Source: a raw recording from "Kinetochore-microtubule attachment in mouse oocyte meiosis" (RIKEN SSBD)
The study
The authors ask how the stability of attachments between kinetochores and spindle microtubules is controlled during meiosis I in mouse oocytes, examining Aurora B/C kinase, PP2A-B56 phosphatase and the stretching of bivalents (paired homologous chromosomes).

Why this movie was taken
It is one oocyte of a set expressing mNeonGreen-Nsl1, PP2A-B56ε-mNeonGreen, or the phosphatase subunit fused to Nsl1 (PP2A-B56ε-mNeonGreen-Nsl1). Nsl1 is a kinetochore protein, so the last fusion was presumably meant to bring the phosphatase to kinetochores. Which one this oocyte had is not recorded. Left panel: green is the fusion, magenta is H2B-mCherry (chromosomes), a confocal maximum projection of 17 planes 1.5 µm apart. Right panel: transmitted light, middle plane only. The field is 30 µm. 60 frames, about 15.1 min apart, run from 0 to 891.3 min; the stage at the first frame is not recorded and no treatment time is given. Six frames are missing and black. Whole-field jumps are probably microscope re-centring. Images are smoothed, contrast is fixed for this movie alone and bleaching is uncorrected, so brightness cannot be compared between movies. Projection hides depth, and microtubules are not labelled.

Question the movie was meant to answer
Where is the green fusion over time, and how do the chromosomes move and arrange themselves in this oocyte?

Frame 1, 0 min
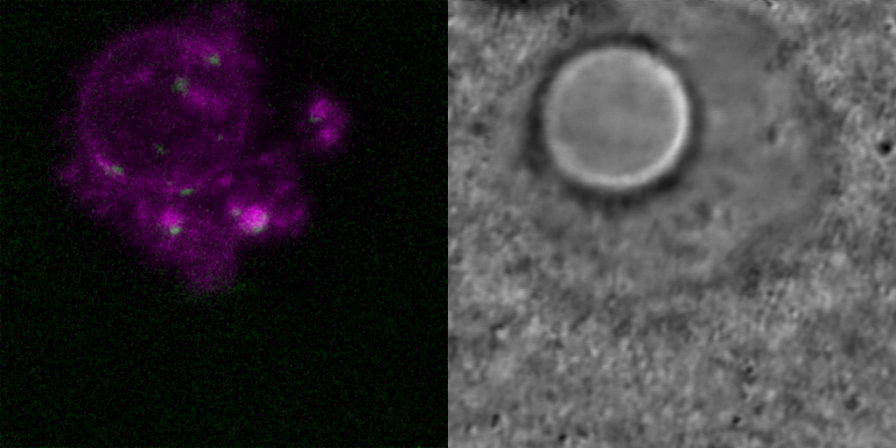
This mouse oocyte is still in, or only just leaving, prophase I arrest. Its nucleus, the germinal vesicle, shows in transmitted light as a smooth, granule-free zone about 20 µm across holding an intact nucleolus of roughly 10 µm. H2B-mCherry marks chromatin wrapped as a shell around that nucleolus, with denser clumps beside it and one apart, so individual bivalents cannot yet be resolved. Chromatin around the nucleolus is typical of fully grown oocytes ready to resume meiosis. Whether the nuclear envelope is still closed cannot be judged here.

The fusion already forms small foci on or beside the chromatin, including at the dense clumps, as expected for centromeres or kinetochores. That would suit an Nsl1-containing construct, but does not identify it.

In mouse oocytes generally, the envelope breaks down, the 20 bivalents condense, and an acentrosomal spindle assembles around them over hours. Homologous kinetochores then attach to opposite poles, and tension stretches each bivalent. Aurora B/C destabilises attachments by phosphorylating kinetochore proteins, while PP2A-B56 opposes it. The experiment asks how that balance sets attachment stability; placing extra phosphatase at kinetochores would probably stabilise attachments, perhaps prematurely. With microtubules unlabelled, chromosome position and stretching will have to report on them.

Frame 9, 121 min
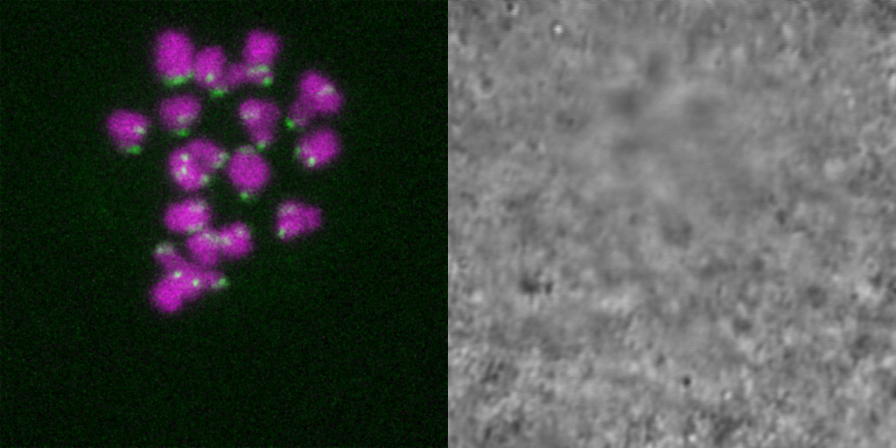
The oocyte has resumed meiosis, and its bivalents are now condensed and separate. The nucleus still has a smooth outline and intact nucleolus at 15 min. By 30 min both are gone and H2B-mCherry has collapsed into a compact mass about 10 µm across, so nuclear envelope breakdown probably falls in that gap. The granule-free zone outlasts it until organelles fill in.

The mass, with one bivalent apart from it by 45 min, loosens from 60 min. By 106 min the bivalents lie scattered, and now span roughly 16 by 19 µm. The fusion stays in discrete foci at one end or edge of chromosomes, as expected for kinetochores on telocentric mouse chromosomes. Many foci face the middle of the cloud, with arms outward. In other mouse oocytes, early prometaphase chromosomes are pushed onto the surface of a microtubule ball with that orientation; the same is probably happening here. Foci sharing one side of a bivalent, and little stretching, suggest most are not yet bioriented.

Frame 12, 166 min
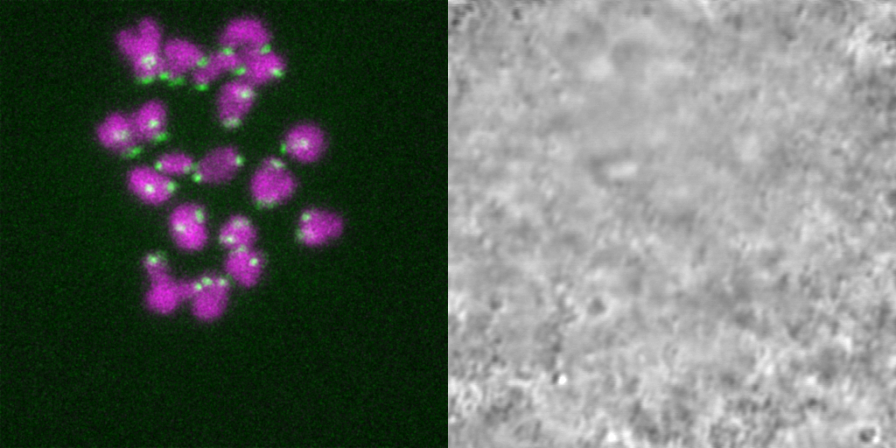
The bivalents are still in early prometaphase: they keep shuffling relative to one another over the 45 min, but none of this adds up to a metaphase plate. The cloud remains about 16 by 20 µm. In its middle, overlapping bivalents come apart between 136 and 166 min. By the end a few, including a slender one and its neighbour, carry fusion foci at opposite ends, about 2–3 µm apart. Some homologous kinetochores may therefore be starting to face, and perhaps be pulled toward, opposite sides, although a tilted bivalent could look similar in projection.

Most peripheral bivalents still turn their foci inward with arms outward, so kinetochores probably remain engaged mainly with the sides of microtubules in a still ball-like array. Without a common stretching axis, there is no sign yet of general biorientation. The fusion stays concentrated in kinetochore-like foci, with no visible spread along the arms.

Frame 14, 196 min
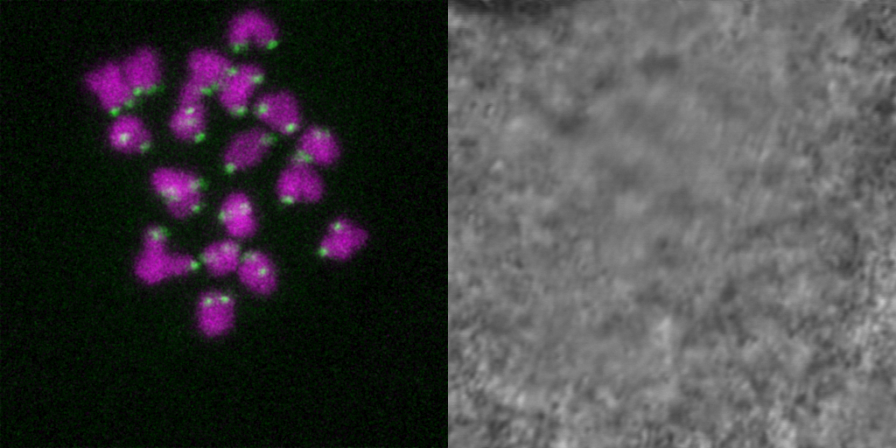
The oocyte remains in prometaphase, with its bivalents spreading apart rather than congressing: the crowded group at one end of the cloud loosens into mostly separate bivalents, and the cloud now spans roughly 19 by 22 µm. Microtubule growth or motors pushing chromosomes outward over an expanding ball could explain this, though rotation of the cloud might contribute.

Some bivalents now open into a V, with fusion foci at the tips and the joined arms pointing outward. The clearest has foci about 3 µm apart, suggesting that its homologous kinetochores are being drawn apart along the ball's surface while chiasmata hold the homologues together. The elongated central bivalent keeps foci at opposite ends, still about 3 µm apart, so its arrangement is persistent but not stretching further. Other peripheral bivalents retain inward foci only 1–2 µm apart.

These separation axes point in different directions, so there is still no shared spindle axis or plate. The fusion remains confined to kinetochore-like foci.

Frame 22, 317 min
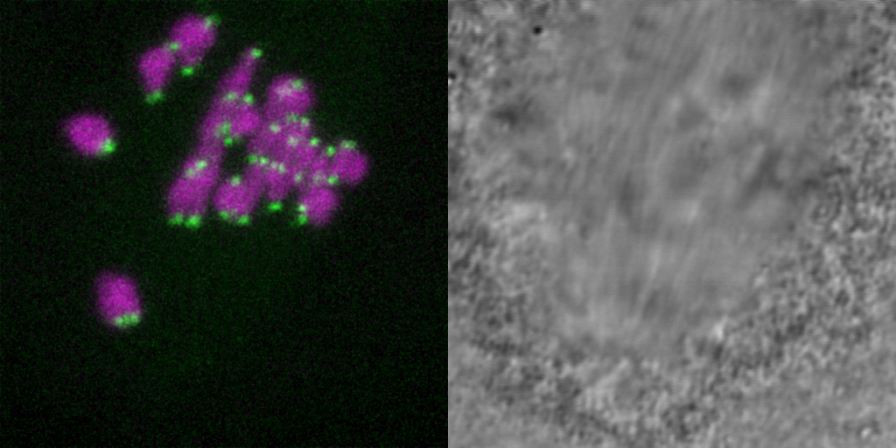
The oocyte is converting its ball-like array into an elongated spindle, and many bivalents are now biorienting on a shared axis. At 211 min they are still scattered. By 242 min the central slender bivalent has stretched from about 3 to 4 µm between its fusion foci, and by 257–272 min several others lie nearly parallel to it. Opposing pulls on homologous kinetochores, resisted by chiasmata, would explain this. By 317 min, fine striations along the same axis cross the organelle-poor zone in transmitted light, probably microtubule bundles.

From 302 min, most bivalents are gathered into a loose, oblique band about 13 µm across, not yet a tight plate. Congression is incomplete: one of two bivalents trailing beyond the band at 302 min seems to have joined it by 317 min. The one left behind keeps its foci at the end facing away from the band, suggesting mono-orientation toward one pole. Another outlier also has one-sided foci, facing the spindle. The fusion remains at kinetochores.

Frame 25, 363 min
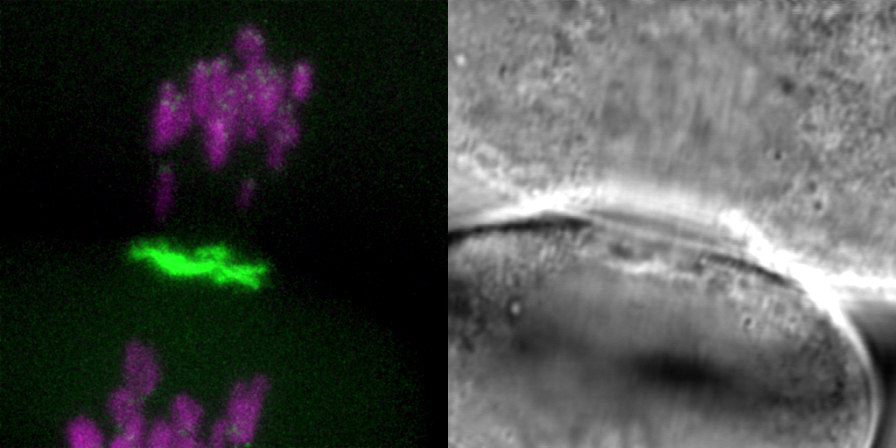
The oocyte has gone through anaphase I and is dividing. At 332 min bivalents still lie in a loose, tilted band with two unaligned outliers. By 347 min two chromosome sets have separated, kinetochore foci generally leading toward the poles and arms trailing, as expected once separase cleaves arm cohesin. One chromosome lags between them. The outlier beyond the band ends up beside the nearer set, possibly undivided, which would mean missegregation.

Anaphase comes 5–5.5 h after envelope breakdown without a tight plate; two of three sibling oocytes took roughly 6.5–7 h, the third about 5 h. Over-stabilised attachments, or a checkpoint silenced by kinetochore phosphatase, could explain an early onset, but are not shown.

By 363 min a membrane boundary separates the sets, probably closing off the first polar body, and two thin chromosomes trail the set on the cytoplasmic side. The fusion, faintly punctate between the sets at 347 min, now forms an intense 9 µm band at the presumed spindle midzone, while kinetochore foci fall to about a third of their contrast at 332 min. In mitosis PP2A-B56 acts at the anaphase central spindle with KIF4A (PMC7108865), so this favours a phosphatase-containing construct.

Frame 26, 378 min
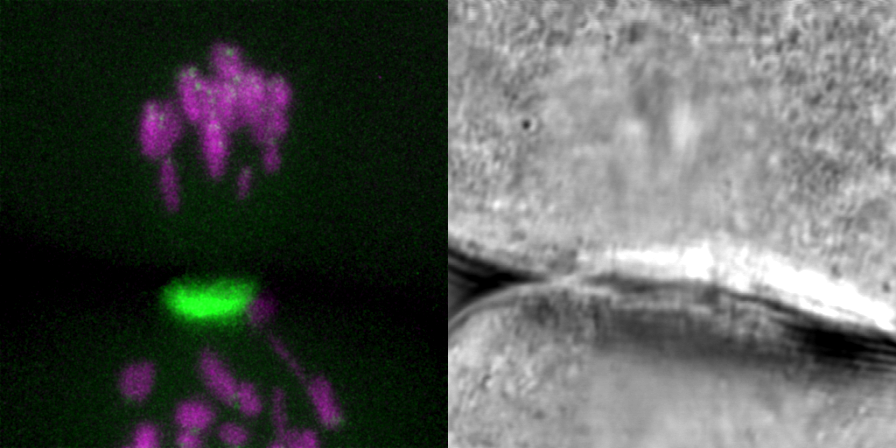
The oocyte is completing cytokinesis, and the constricting furrow is probably gathering the spindle midzone into a midbody. The fusion's ragged midzone band shrinks from about 9 to 6 µm and becomes a thick, smooth, slightly cupped plate. In transmitted light, clefts now run inward along the cell boundary toward it. Whether the cells are still joined at that point cannot be resolved.

The compact chromosome set draws farther from the midzone, from roughly 11 to 13 µm centre to centre, with kinetochore foci mostly on its poleward side. The two thin chromosomes still trail it, so segregation remains uneven. The other set, partly out of view and probably in the polar body, is more scattered. One of its chromosomes draws out a thin H2B-mCherry thread toward a faint chromatin mass beside the plate. This may be lagging chromatin caught near the closing furrow, stretched by merotelic attachment or unresolved linkage, although projection could align separate pieces.

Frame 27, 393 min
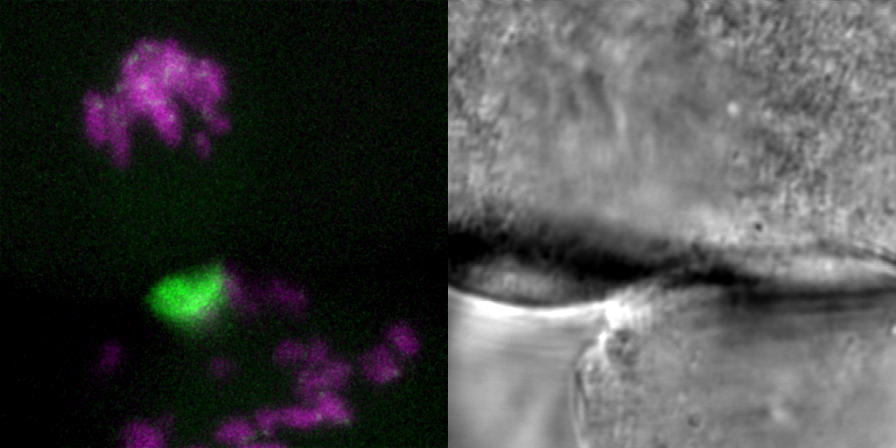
The oocyte is probably compacting its midzone into a midbody as the first polar body rounds up. The fusion's plate narrows from about 6 to 5 µm, thickens and tilts into a plug. In transmitted light, a curved polar body edge now meets the cell boundary close to that plug, as expected where the furrow pinches the midzone. Whether the cells have separated remains unresolved.

The set retained in the oocyte gathers as its stragglers catch up: its length along the division axis falls from about 11 to 9 µm, and the two thin trailing chromosomes now barely protrude. The set is only slightly farther from the midzone, so separation has slowed. Faint fusion foci persist on it.

The polar body chromosomes stay scattered and have rearranged. The thread is no longer distinct, but faint chromatin still abuts the plug and now extends away from it as two lumps. The thread may have broken or retracted, or turned in projection; a chromosome lingering near the furrow still fits uneven segregation.

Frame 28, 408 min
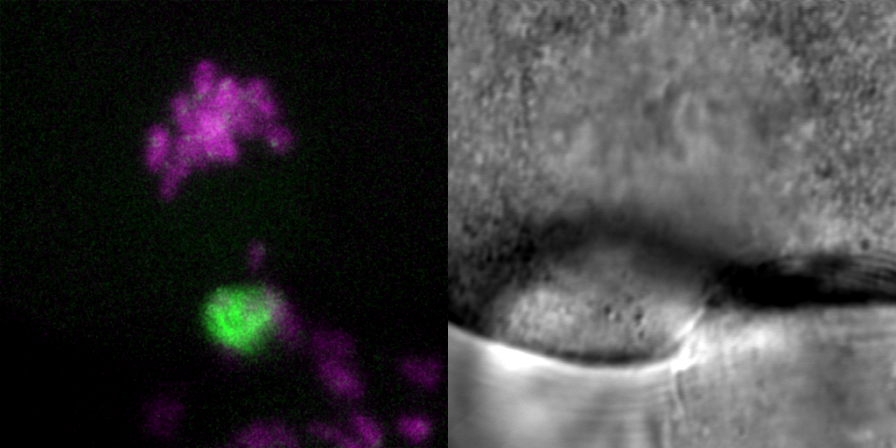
The oocyte's chromosome sets have stopped moving apart, and the remnant midzone has probably been compacted into a midbody. The retained set lies about 13 µm from the fusion's plug, no farther than before, so anaphase movement seems over. Its chromosomes remain condensed in an organelle-poor zone, as expected in oocytes entering meiosis II without an interphase. It is clustered but not aligned, with a protruding chromosome and faint fusion foci.

The plug rounds from a tilted wedge into a disc about 5 µm across, so it has changed shape or turned rather than clearly narrowed. It still sits where membranes meet in transmitted light, beside a growing lens-shaped bulge, so the division site is still being remodelled; abscission cannot be judged.

A small, faint H2B-mCherry body now lies between plug and retained set. It could be a straggler lost from that set, or chromatin that had been beside the plug. Other chromatin still extends from the plug toward the scattered polar body chromosomes, so segregation remains untidy.

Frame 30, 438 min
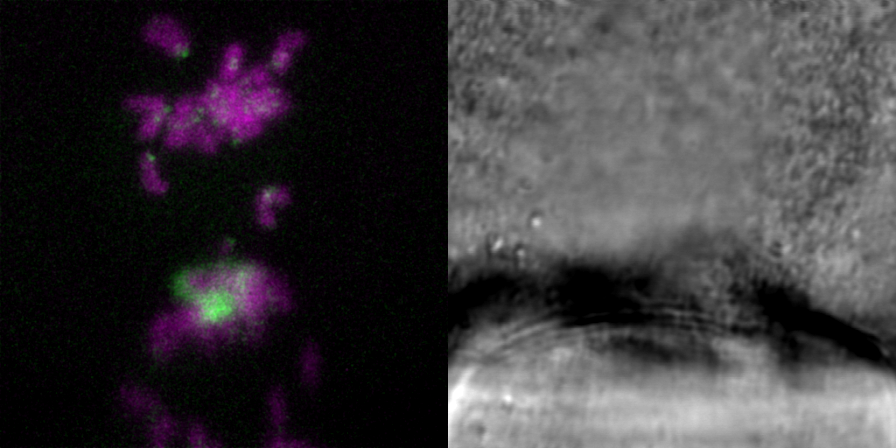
The oocyte is probably entering prometaphase II, with a new spindle forming around the retained chromosomes. They loosen from a cluster about 10 µm across into an irregular band about 12 µm wide, roughly perpendicular to the old division axis. By 423 min two chromosomes have separated from the side nearer the division site, and by 438 min another lies beyond the opposite side. These three outliers turn their fusion foci toward the band with arms outward, so polar ejection forces or lateral microtubule contact may be acting before stable attachment, much as in early meiosis I.

Fusion foci become distinct again across the set, suggesting that it re-accumulates at kinetochores, though turning of the chromosomes could contribute. Meanwhile the plug dims and breaks into a ragged hook, probably as the midbody disassembles. H2B-mCherry chromatin now overlaps it; polar body chromosomes have moved there or shifted in projection, as the bulging polar body has also left the middle plane. Abscission remains unresolved.

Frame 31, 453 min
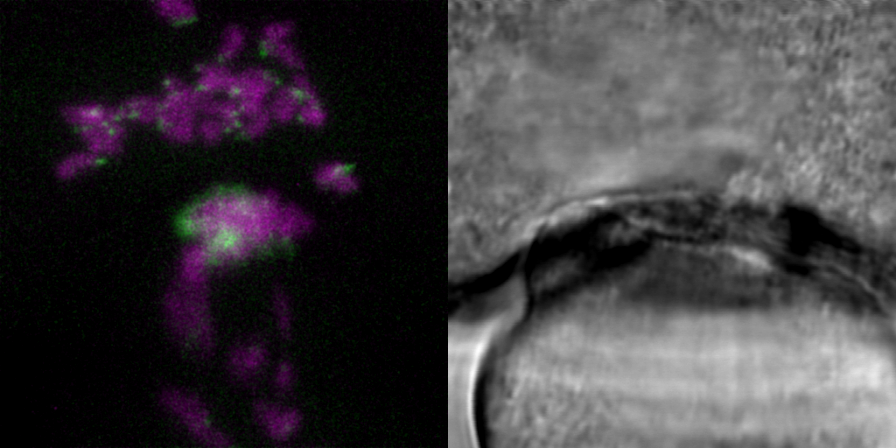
The oocyte appears to be moving further into prometaphase II. Its retained chromosomes spread from a band about 12 µm wide to roughly 18 µm, with one group drawn out to the side; the outlier that lay beyond that end has probably joined it. A new, still unfocused spindle array could be pushing them apart, though rotation would also widen the projected band. The fusion forms many sharp foci, some in close pairs that may be sister kinetochores, supporting renewed kinetochore enrichment. Two outliers remain, so there is no plate.

The band's distance from the former plug falls from about 13 to 8 µm, so the chromosomes have approached the division site, or the two cells have turned.

There, the fusion no longer forms a compact plug but a fainter, uneven rim around a chromatin mass about 8 µm across, with chromatin trailing into the polar body. The polar body's edge and the boundary between the cells are now distinct, and the mass overlaps that boundary. Chromatin may be trapped there; projection leaves this and abscission unresolved.

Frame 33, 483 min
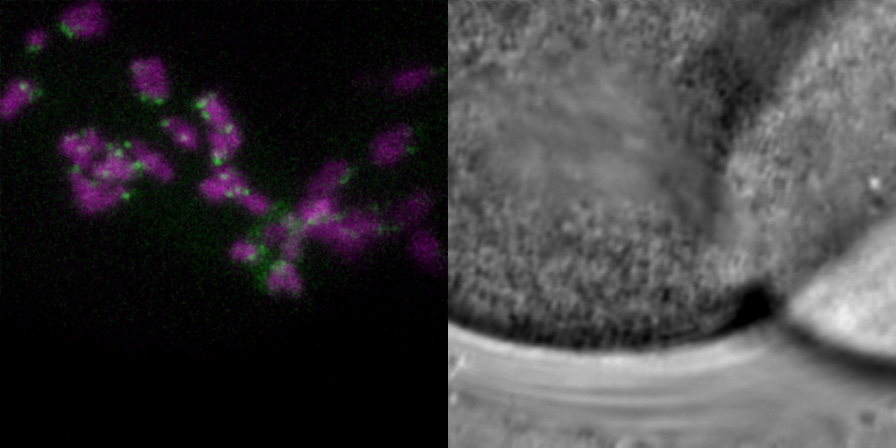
The oocyte remains in a disordered prometaphase II: its retained chromosomes have broken from a band into scattered singles and one cluster, spread over about 18 µm. Several outlying chromosomes keep their fusion foci toward the middle of the cloud with arms outward. Outward pushing over an unfocused microtubule array, without stable biorientation, would explain this, but microtubules are unseen and the cells have turned or been re-centred during this 30 min gap.

At the division site, the compact chromatin mass has loosened into separate chromosomes, making permanent trapping of one solid clump less likely. The fusion's rim there has faded to a weak haze, as expected if midzone remnants are dispersing, while kinetochore foci stay sharp.

The two sets, about 8 µm apart centre to centre at 453 min, now project as a nearly continuous chain of chromosomes across the junction. In transmitted light a deep cleft remains, but no membrane can be followed beyond it. The cells have probably tilted so that the boundary leaves the middle plane; incomplete division could look the same, so closure stays unresolved.

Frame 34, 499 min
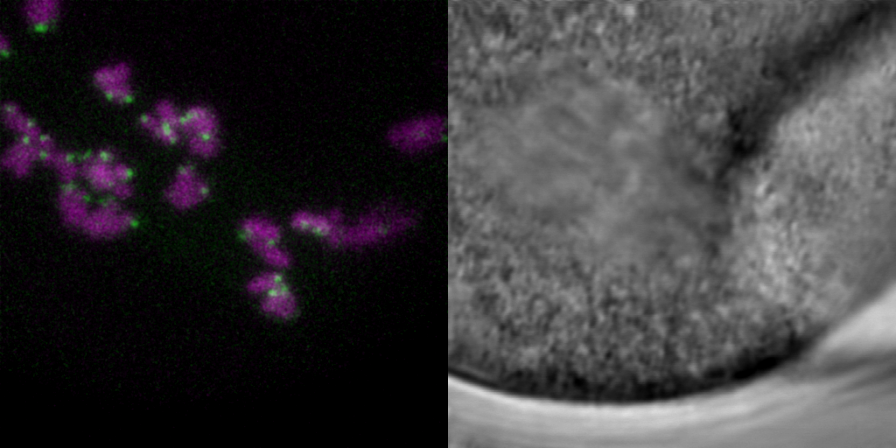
The oocyte and polar body are letting go of the chromosomes that crowded their junction, as the last midzone material disperses. These chromosomes have come apart into two compact bodies and an elongated group reaching into the polar body, while the fusion's haze there has nearly vanished. They carry sharp kinetochore foci, so they seem free to move and perhaps to be caught by microtubules from either side.

In transmitted light the deep cleft has become a shallow notch on one side while the opposite cleft persists, and no membrane shows between the nearest of these chromosomes and the oocyte's organelle-poor zone. The single middle plane cannot tell an open connection from a boundary that has tilted out of focus, so which cell holds them, and whether the polar body is closed, remain unknown.

The main set remains in prometaphase II-like disorder. Its outliers still turn foci inward, arms outward, and no plate forms. The continuous chain seen at 483 min has opened into a gap of about 4 µm, so it was transient or partly a projection overlap.

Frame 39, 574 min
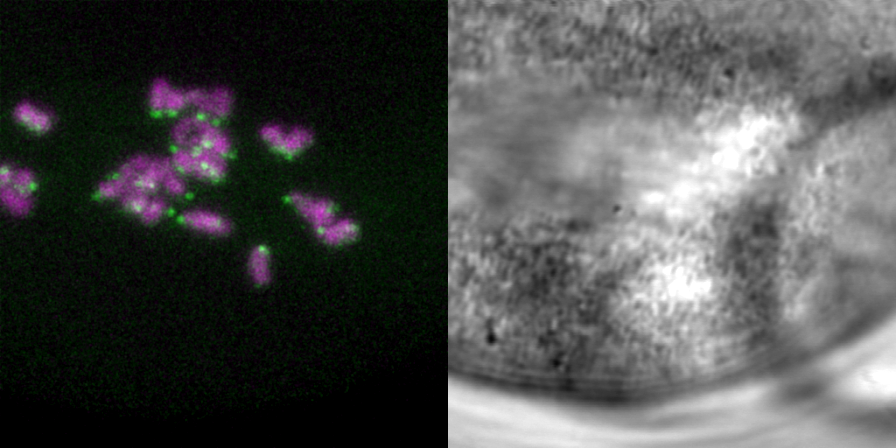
The oocyte's spindle array has probably recruited the chromosomes left near the division site, while the main polar body chromatin stays apart. That junction group first bunches together, then by 529 min separates into individual chromosomes, and by 574 min these lie around the main cloud, some with fusion foci turned toward it and arms outward. Capture by a common microtubule ball, with arms pushed outward, would explain this, although microtubules are unseen.

At 529 min a dark boundary runs from the deep cleft across to the opposite notch, with these chromosomes projected on the oocyte side and a blurred chromatin mass about 5 µm beyond them, so the polar body is probably separate, though closure remains unproven. By 574 min its chromatin has left view. The main chromosomes draw into a cluster about 9 µm across, but outliers on both sides show continuing prometaphase II-like disorder.

The fusion now begins to coat the chromosome arms as well as the kinetochores: its arm signal roughly doubles relative to H2B-mCherry between 499 and 574 min, and whole chromosomes become faintly outlined. Polar body chromatin stays nearly unlabelled, so leakage of H2B-mCherry signal does not explain this; in mitosis RepoMan brings PP2A-B56 to chromatin when Cdk1 is active (PMC4703885), a possible route here.

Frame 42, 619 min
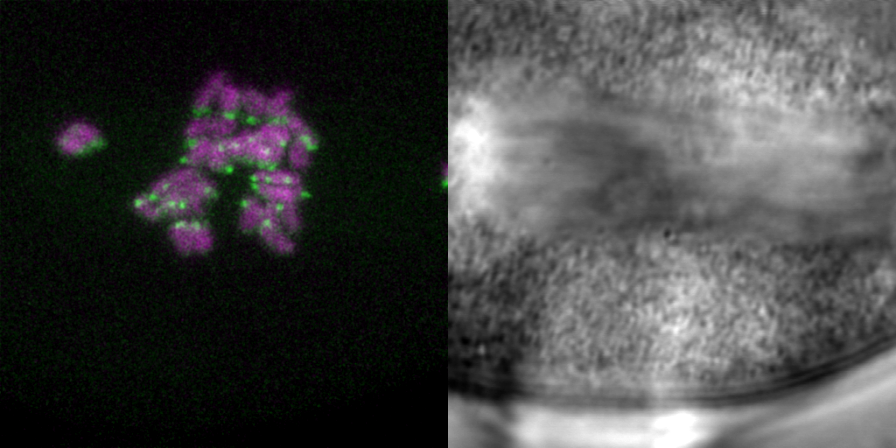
The oocyte has probably bipolarised its second meiotic array, and most of its chromosomes are now congressing. In transmitted light, fine striations come to run lengthwise through an elongated organelle-poor zone, probably microtubule bundles of a spindle. The scattered cloud, some 24 µm across along this axis at 574 min, gathers into a loose group about 12 µm across. The chromosomes on the side away from the division site join first, by 589 min, and most of those nearer it follow by 604 min, supporting their capture by one shared spindle.

Two chromosomes fail to follow. One stays about 10 µm from the group's centre with its foci mainly facing the group, so polar ejection or lateral contact may explain its position better than poleward pulling by kinetochores. The other, on the division-site side, moves farther out to the field edge; its foci show no clear orientation.

Some fusion foci form close pairs, perhaps sister kinetochores, but they lack one common orientation and the group is still open on one side, so this is not a metaphase plate. The fusion is brightest at kinetochores but also lines the arms, at about two-fifths of focus brightness by 604 min.

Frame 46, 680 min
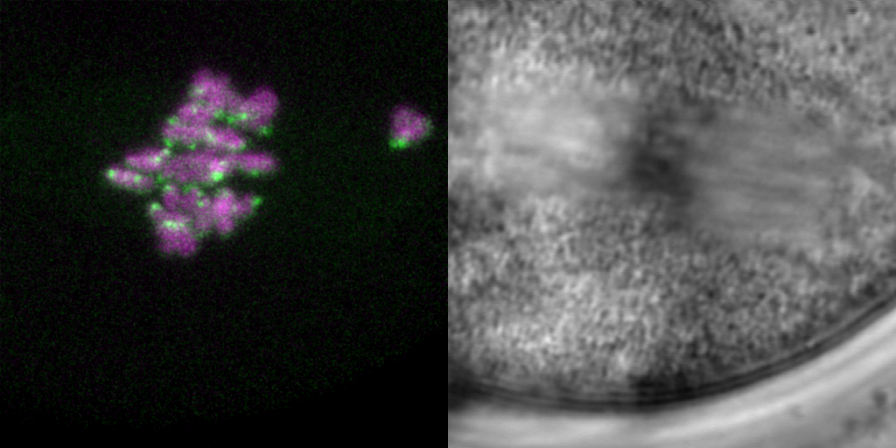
The oocyte is drawing its chromosomes further toward the middle of the second meiotic spindle, but alignment remains incomplete. The gap that split the group closes by 650 min, and many chromosomes now lie elongated along the same axis as the fine striations in the organelle-poor zone. Pulling on kinetochores or lateral sliding along microtubule bundles would explain this shared order.

The outlier away from the division site moves from about 10 to 8 µm from the group's centre by 650 min, and has probably joined it by 680 min, where two chromosomes protrude on that side. The other outlier stays about 14 µm away. It projects near the tapering end of the striated zone, so it is probably near a spindle pole and has not yet congressed.

The group is still roughly 11 µm thick along the spindle and 13 µm across, with fusion foci scattered throughout rather than in two facing rows, so uniform biorientation is not evident. The fusion also keeps spreading over the arms, which at 650 min carry nearly half the brightness of the kinetochore foci.

